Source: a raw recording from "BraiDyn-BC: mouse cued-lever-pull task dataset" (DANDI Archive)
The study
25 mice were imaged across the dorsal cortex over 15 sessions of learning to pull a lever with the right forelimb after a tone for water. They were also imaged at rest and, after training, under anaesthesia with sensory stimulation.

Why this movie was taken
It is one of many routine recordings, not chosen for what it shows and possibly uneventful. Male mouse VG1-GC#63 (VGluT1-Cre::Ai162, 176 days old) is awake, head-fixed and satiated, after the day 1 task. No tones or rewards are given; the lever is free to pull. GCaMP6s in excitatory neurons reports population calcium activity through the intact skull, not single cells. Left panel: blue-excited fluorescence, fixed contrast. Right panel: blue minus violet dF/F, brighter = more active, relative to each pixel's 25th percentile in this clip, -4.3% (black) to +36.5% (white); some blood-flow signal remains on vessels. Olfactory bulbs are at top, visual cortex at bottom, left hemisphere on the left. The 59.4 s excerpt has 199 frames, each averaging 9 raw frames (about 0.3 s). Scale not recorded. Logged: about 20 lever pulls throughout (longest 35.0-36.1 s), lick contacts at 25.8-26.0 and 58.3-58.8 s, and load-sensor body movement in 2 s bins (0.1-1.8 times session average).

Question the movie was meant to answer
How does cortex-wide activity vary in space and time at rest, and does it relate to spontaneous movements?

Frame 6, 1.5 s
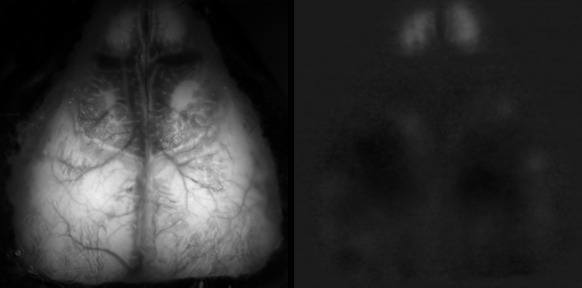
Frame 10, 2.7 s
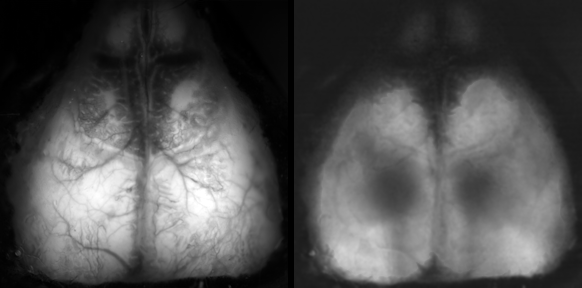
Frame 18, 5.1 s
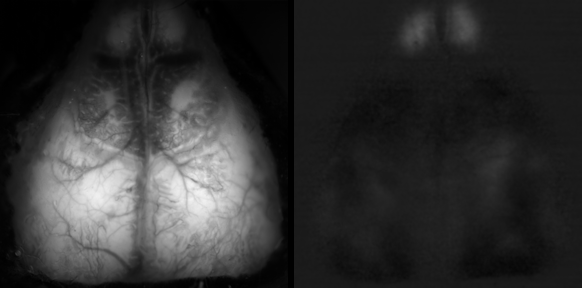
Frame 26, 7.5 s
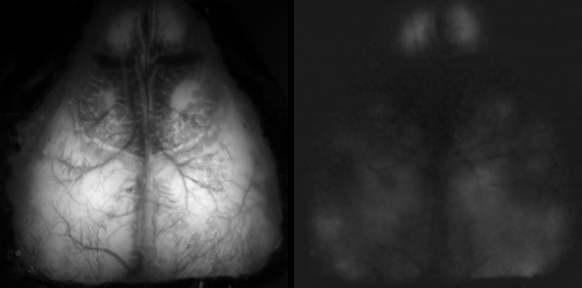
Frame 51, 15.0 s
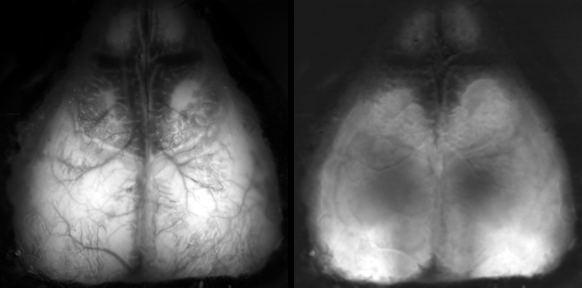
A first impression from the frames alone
Bursts may fall into two types, with and without medial parietal recruitment, and the type may relate to lever pulling. Frames show round, mirror-image weak zones at 2.7, 15.0, 45.6 and 52.5 s, but nearly filled zones at 6.6 and 33.9 s; the notes add filled zones at 10.5, 12.3 and 38.4 s. The filled bursts listed all have a logged pull, and three clear gap bursts (2.7, 15.0, 45.6-45.9 s) have none. Exceptions exist: 0.6 and 52.5 s have gaps with pulls, 18.0 s has a partial gap with a pull, and 19.8 s is fairly full without one. Bright resting fluorescence lowers dF/F there but cannot by itself explain changes between events. Inference: parietal cortex may join when the body actually moves, through sensory feedback or postural command, while the gap type is internally generated. The notes treat the variation but do not sort it by pull.

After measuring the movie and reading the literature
Cortex-wide bursts variably skip paired medial parietal patches
In awake mice, bursts of activity that sweep nearly the whole brain surface sometimes leave out a matching patch on each side, probably trunk and hindlimb touch cortex; how much it joins is a sliding scale rather than two types, and it followed body movement in four of six one-minute recordings, but not in the one where it was first noticed.

Every few seconds this mouse's cortex is swept by a burst of excitatory activity. In some bursts two mirror-image patches in medial parietal cortex stay weak; in others they fill in. That is real. Patch/surround ratio runs from 0.37 at 2.7 s to 1.12 at 10.5 s, the two sides vary together (rho 0.92), and pixel noise is about 0.06% dF/F. The contrast survives without baseline division or violet subtraction, and clipping occurs in filled bursts, not gaps.

There are not two evident types: the 25 ratios form one continuous distribution. Pull sorting is weak: 0.70 with a pull, 0.57 without (p = 0.125), reaching p = 0.025 only if peaks may shift by a frame. Gaps occur in 6 of 18 pull and 3 of 7 no-pull bursts.

The first reader proposed that the patch joins when the body moves. In this movie the load sensor does not support that: rho is -0.17, and 4 of 5 bursts at above-average load are gaps against 5 of 20 at lower load. Load is known only as 2 s means, so mistiming could hide an effect, but I cannot test that.

Elsewhere movement does predict it. The variable gap appears in all five other movies, including two other mice. The ratio rises with load in four of them (rho 0.56-0.83) and not in rec_16131068 (-0.04). Across their 68 bursts r is 0.51-0.56, whatever is controlled, while pull gives 0.10-0.17. Gaps fall from 16 of 34 low-load bursts to 2 of 34 high-load ones. Including the main movie r is 0.36 (p = 0.0005, 93 bursts); it survives a fixed ROI, other thresholds and dropping any movie, and frontal, lateral, visual and retrosplenial regions show no such rise. At rest, however, pull outperforms load across three mice.

My best explanation is that the patch is hindlimb/trunk somatosensory cortex, joining in proportion to body movement. Seen: the gap, its gradation, its link to load in 4 of 6 movies. Untested: anatomy, body part, cause, feedback versus command. It is not shown for mice beyond these three. Interictal-like events are an unlikely rival; the authors report none.

The source paper says somatosensory and motor activity correlates with pulls in a task session; I found no burst sorting or gap. The nearest paper, PMC10986998, shows limb somatosensory areas best distinguish moving from resting mice. What remains is the bilateral omission from otherwise cortex-wide bursts, a modest extension. Full sessions with raw-rate load and video would settle it.

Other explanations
1. Lever pulling itself sets the recruitment. For: main +-1-frame p = 0.025; three resting movies pooled r = 0.54-0.61, p = 0.0002, and pull survives load there (0.48-0.53) better than load survives pull (0.07-0.19), which counts against my reading at rest. Against: same-mouse task sessions r = -0.19 to -0.31 n.s.; in rec_16131021 gaps accompany 7 of 15 pull and 1 of 5 no-pull bursts; over six movies gaps are 16 of 59 pull and 11 of 34 no-pull bursts (summed); the main pull map is strongest at a midline vessel, mean t in the zone 1.4. Probability 0.2; at rest a pull may be a better-timed marker of movement than a 2 s load mean.
2. Duration: brief events skip the zone, sustained bouts recruit it. Ratio~width rho 0.64 in 2 of 6 movies (p = 0.002, 0.018), 0.46 in a third (p = 0.08), none in the main movie (0.19), rec_16131053 or rec_16131068. May be the same variable as movement. Contributing, 0.3.
3. Brief gap events are interictal-like activity of a GCaMP6 line. For: >10% dF/F, brief, frequent. Against: authors report none (Fig. S2 not seen); Slc17a7;Ai95 0/7 in PMC5604087, Ai162 not in the passages read. 0.3 s frames cannot test waveform. 0.1.
4. Baseline division, saturation, violet correction. Against: a check. <0.05.

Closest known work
Nearest: PMC10986998 (opened passages): forelimb and hindlimb somatosensory areas are most informative for classifying moving versus resting mice from cortex-wide calcium. Same: limb S1 tracks body movement. Differs: treadmill locomotion and a decoder. Left as new: the graded, bilateral omission of this zone from otherwise cortex-wide bursts.
PMC7332290 (opened passages): HL signal chosen for its association with body movements and correlated with video movement; task trials, no gap.
PMC11136495 (opened passages): movement/arousal-correlated neurons concentrate in M1 and upper/lower-limb S1 in an example session; cellular, no gap.
PMC4909937 (opened passages): bilateral hindlimb-seeded spontaneous networks; no movement-dependent omission in the passages read.
PMC5604087 (opened passages): large aberrant events in GCaMP6 lines; a rival.

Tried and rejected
Bimodality. Clipping and baseline division. In the main movie none of inter-burst interval, load, time, pre-burst level, rise or amplitude explains the ratio (all n.s.); olfactory bulb signal rho -0.38, p = 0.06, not pursued. Weighting load by neighbouring bins changed nothing (0.37). Parietal delay: parietal peak at lag 0 in 11 of 17 pull and 5 of 7 no-pull bursts. Zone-specific pull effect in the main movie. Duration (2 of 6). The 2 s parietal residual vs load was 0.35 (p = 0.07) in the main movie and 0.30 (p = 0.10) in rec_16131068; in the other four 0.45-0.74, p = 0.034, the lowest value 28 shifts allow. Visual share of the burst falls with load (r = -0.21, p = 0.047), so the zone is not the only region that varies. Pulls coincide with burst activity generally (r = 0.52, shift p < 0.01), so pull and no-pull bursts are unbalanced.

